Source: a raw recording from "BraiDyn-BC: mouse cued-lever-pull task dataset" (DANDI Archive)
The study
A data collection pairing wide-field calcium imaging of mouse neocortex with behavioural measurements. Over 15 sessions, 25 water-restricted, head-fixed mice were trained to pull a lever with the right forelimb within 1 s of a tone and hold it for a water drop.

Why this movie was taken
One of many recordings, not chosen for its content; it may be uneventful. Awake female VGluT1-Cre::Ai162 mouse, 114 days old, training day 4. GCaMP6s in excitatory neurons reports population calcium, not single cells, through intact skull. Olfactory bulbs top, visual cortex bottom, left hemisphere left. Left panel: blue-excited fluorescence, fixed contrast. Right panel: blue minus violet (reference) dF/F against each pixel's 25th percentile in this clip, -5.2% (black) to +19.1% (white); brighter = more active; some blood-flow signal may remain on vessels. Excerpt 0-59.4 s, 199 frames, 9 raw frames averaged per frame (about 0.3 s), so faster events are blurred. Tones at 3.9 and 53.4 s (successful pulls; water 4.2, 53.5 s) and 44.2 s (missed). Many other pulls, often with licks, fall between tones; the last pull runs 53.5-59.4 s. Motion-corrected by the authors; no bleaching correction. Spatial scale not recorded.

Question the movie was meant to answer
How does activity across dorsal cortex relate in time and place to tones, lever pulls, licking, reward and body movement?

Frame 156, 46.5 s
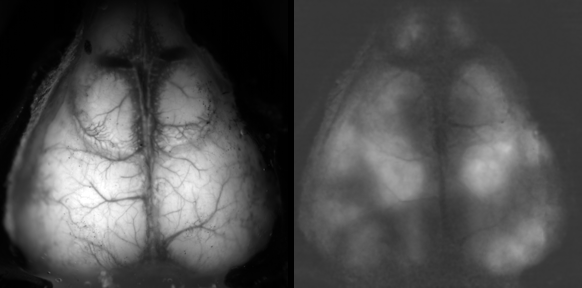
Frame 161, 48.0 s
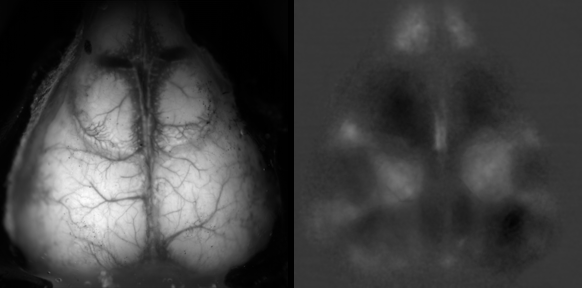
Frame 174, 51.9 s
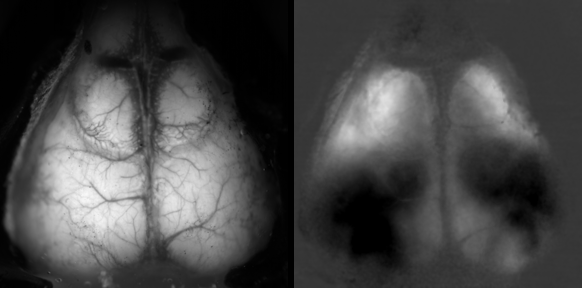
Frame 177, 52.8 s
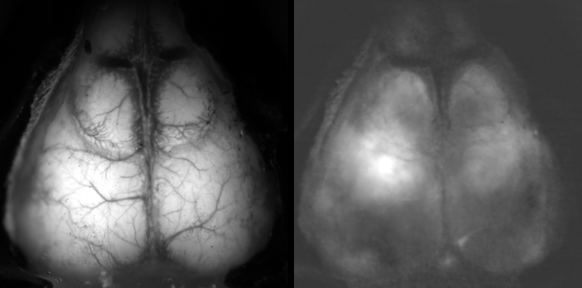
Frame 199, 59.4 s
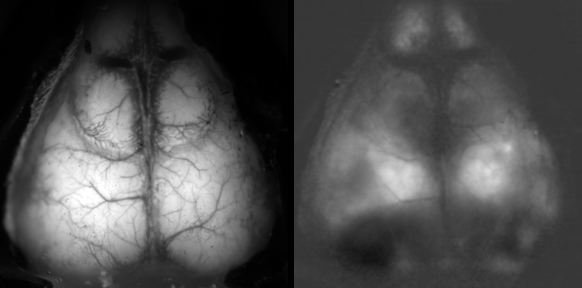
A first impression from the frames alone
A repeated visual-to-frontal/mouth-to-limb sequence that jumps over suppressed limb cortex during stillness. Seen: at 50.7 s visual cortex is strongly active while both limb areas are far below baseline. By 51.9 s frontal and mouth areas dominate and visual cortex is suppressed, and at 52.5-52.8 s left limb cortex ignites. Most of this order also appears at 2.7-5.1 s, and partly near 32.7-34.8 and 43.2-46.5 s. Activity moves between distant areas while limb cortex between them stays dark, so it is not a simple wave spreading across the sheet. Inference: a stereotyped internal cycle that runs during pull-free stillness and ends in movement. Alternatives are eye movement, low-arousal slow fluctuation, motor preparation, or the abnormal synchronous events known in some GCaMP6 lines.

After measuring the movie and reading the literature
Visual-cortex flash, then frontal, mouth and limb cortex
While the mouse sat still its visual cortex sometimes flashed for about half a second, and frontal, mouth and limb areas later lit up as it began to lick or pull; but across five task clips that order followed visual flashes no more often (8 of 17) than it followed other still moments.

Tests first. The order frontal-mouth-limb followed a visual flash in 8 of 17 events, against 9.1 expected from other still frames, and it was at chance against time-matched frames and shifted visual traces too. Movements after stillness were ordered in 12 of 22 with a flash before them and 17 of 32 without. The tests that would settle cause (pupil, eye and face video, 30 Hz frames, LFP) could not be run here.

What is seen: at 50.4-52.8 s visual cortex flashes to 9-13% in one 0.3-s frame while limb cortex is below baseline; frontal and mouth cortex then climb, and limb cortex ignites, left before right. Blue-only fluorescence agrees, so the subtraction did not create it. Of the four named episodes, two have the order by half-rise, and in one of these frontal cortex was rising before the bilateral flash. The others lack a frontal or mouth stage. Limb cortex is dark between, but medial cortex is not. Averaging nine frames could hide a fast spread, so 'jump' is not shown. A one-minute excerpt with four hand-picked episodes can also make a cycle seem regular; a 3-4 s interval extended by pulls would favour alternating stillness and movement (inference).

The episodes end in logged licks or pulls. Averaged over movements after stillness, frontal cortex rises first and limb last in four other task movies, though barely so in the main movie, and only 29 of 54 single movements are strictly ordered.

Against this reading: from a pre-flash baseline, frontal and mouth cortex rise more than in matched still frames, with positive mean excess in 4 of 5 task movies. Without the main movie frontal significance depends on threshold (p=0.012 to 0.153). Measured from the flash frame no excess is left, so it looks like joint activation, not a later visual-to-frontal step. A shared facial or eye movement, or an arousal change, is untested.

Eighteen flashes in five of six clips are regional, graded and about 0.05 Hz, unlike published epileptiform events, but averaging prevents a width test.

Nearest known work is PMC9671502 on dynamics before self-initiated pulls, with visual-to-motor cascades (PMC8186564) and visual-burst motifs (PMC12871110). The source paper plots pull-aligned maps (Fig. 7 caption). What is left as new is a weak joint rise at flashes in these clips, no more.

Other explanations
1. Stereotyped internal visual-to-motor cycle: about 7%. For: pre-flash-baseline excess, two similar episodes. Against: order at chance in three nulls, equal with and without flash (12/22 vs 17/32), frontal first at frame 9. Low power: 16-18 events cannot exclude a modest effect.
2. Saccade, blink, whisk or face movement behind the flash and the concurrent frontal/mouth rise: about 30% as flash cause, compatible with the best explanation. For: frontal and mouth rise with, not after, the flash. Against, weakly: recordings in darkness, low load sensor (0.2 at 50-52 s). Untested; needs eye and face video.
3. Low-arousal synchronous fluctuation as flash cause: about 50%, compatible. For: stillness, limb below baseline, frequent undershoot. Untested; no pupil record here.
4. Epileptiform events: under 10%. Against: regional, graded 3-17%, about 0.05 Hz versus 0.1-0.5 Hz brief stereotyped events (PMC5604087). Not decisive: nine-frame averaging hides true width, no LFP, and Ai162 was not found in the passages read.
5. Blood flow, clipping or averaging artefact: under 3% for the flashes (blue-only matches), but averaging can turn a fast spread into an apparent jump.
6. Tone response: fits 44.1 s partly (visual was already up); the 2.7, 32.7 and 50.7 s flashes have no tone.

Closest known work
NEAREST: PMC9671502 (opened by keyword). Same: wide-field calcium imaging before self-initiated lever pulls, quiescence and slow stereotyped dynamics before the pull, limb and motor cortex most informative. Differs: visual cortex least informative; no discrete visual flash in the passages read.
PMC8186564 (opened by keyword): transient visual then sustained secondary and primary motor activity without movement; widespread anterior motor activity at licking. Differs: driven by visual stimuli; here it is dark.
PMC12871110 (opened by keyword): cortex-wide motifs at rest and around forepaw movement, including a localised visual burst (motif 8). Nearest to the flash alone.
PMC5604087 (opened by keyword): epileptiform events in GCaMP6 lines; more frequent and stereotyped.
PMC8285666, PMC10255067, PMC10506534: abstracts only. PMC3928052 could not be opened.
LEFT AS NEW: only the joint small frontal/mouth rise with dark-time visual flashes, weakly shown here.

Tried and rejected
Needed tests run: order vs random still frames, vs time-matched frames, vs circular shifts, and with/without a flash per movement: all at chance. Flash advancing movement: no. High-passed visual leading frontal: no, best lag 0 to -0.6 s in task movies. Flash-triggered frontal/mouth excess: present from a pre-flash baseline, gone from the flash frame, threshold-dependent without main. Dropping the low-limb rule (broad flashes, 41): order 12 vs 16.7, p=0.96.

Needed tests that could not be run: pupil, eye, whisker and face video; raw 30 Hz frames; LFP; all sessions. My detector at first missed the slow 44.1 s event; a check adds it. Check that the order test can see a case: it scores the 2.7 s and 50.7 s episodes as ordered.

Limits: hand-placed ROIs, events within a movie not independent, no multiple-test correction, so small p values are optimistic.

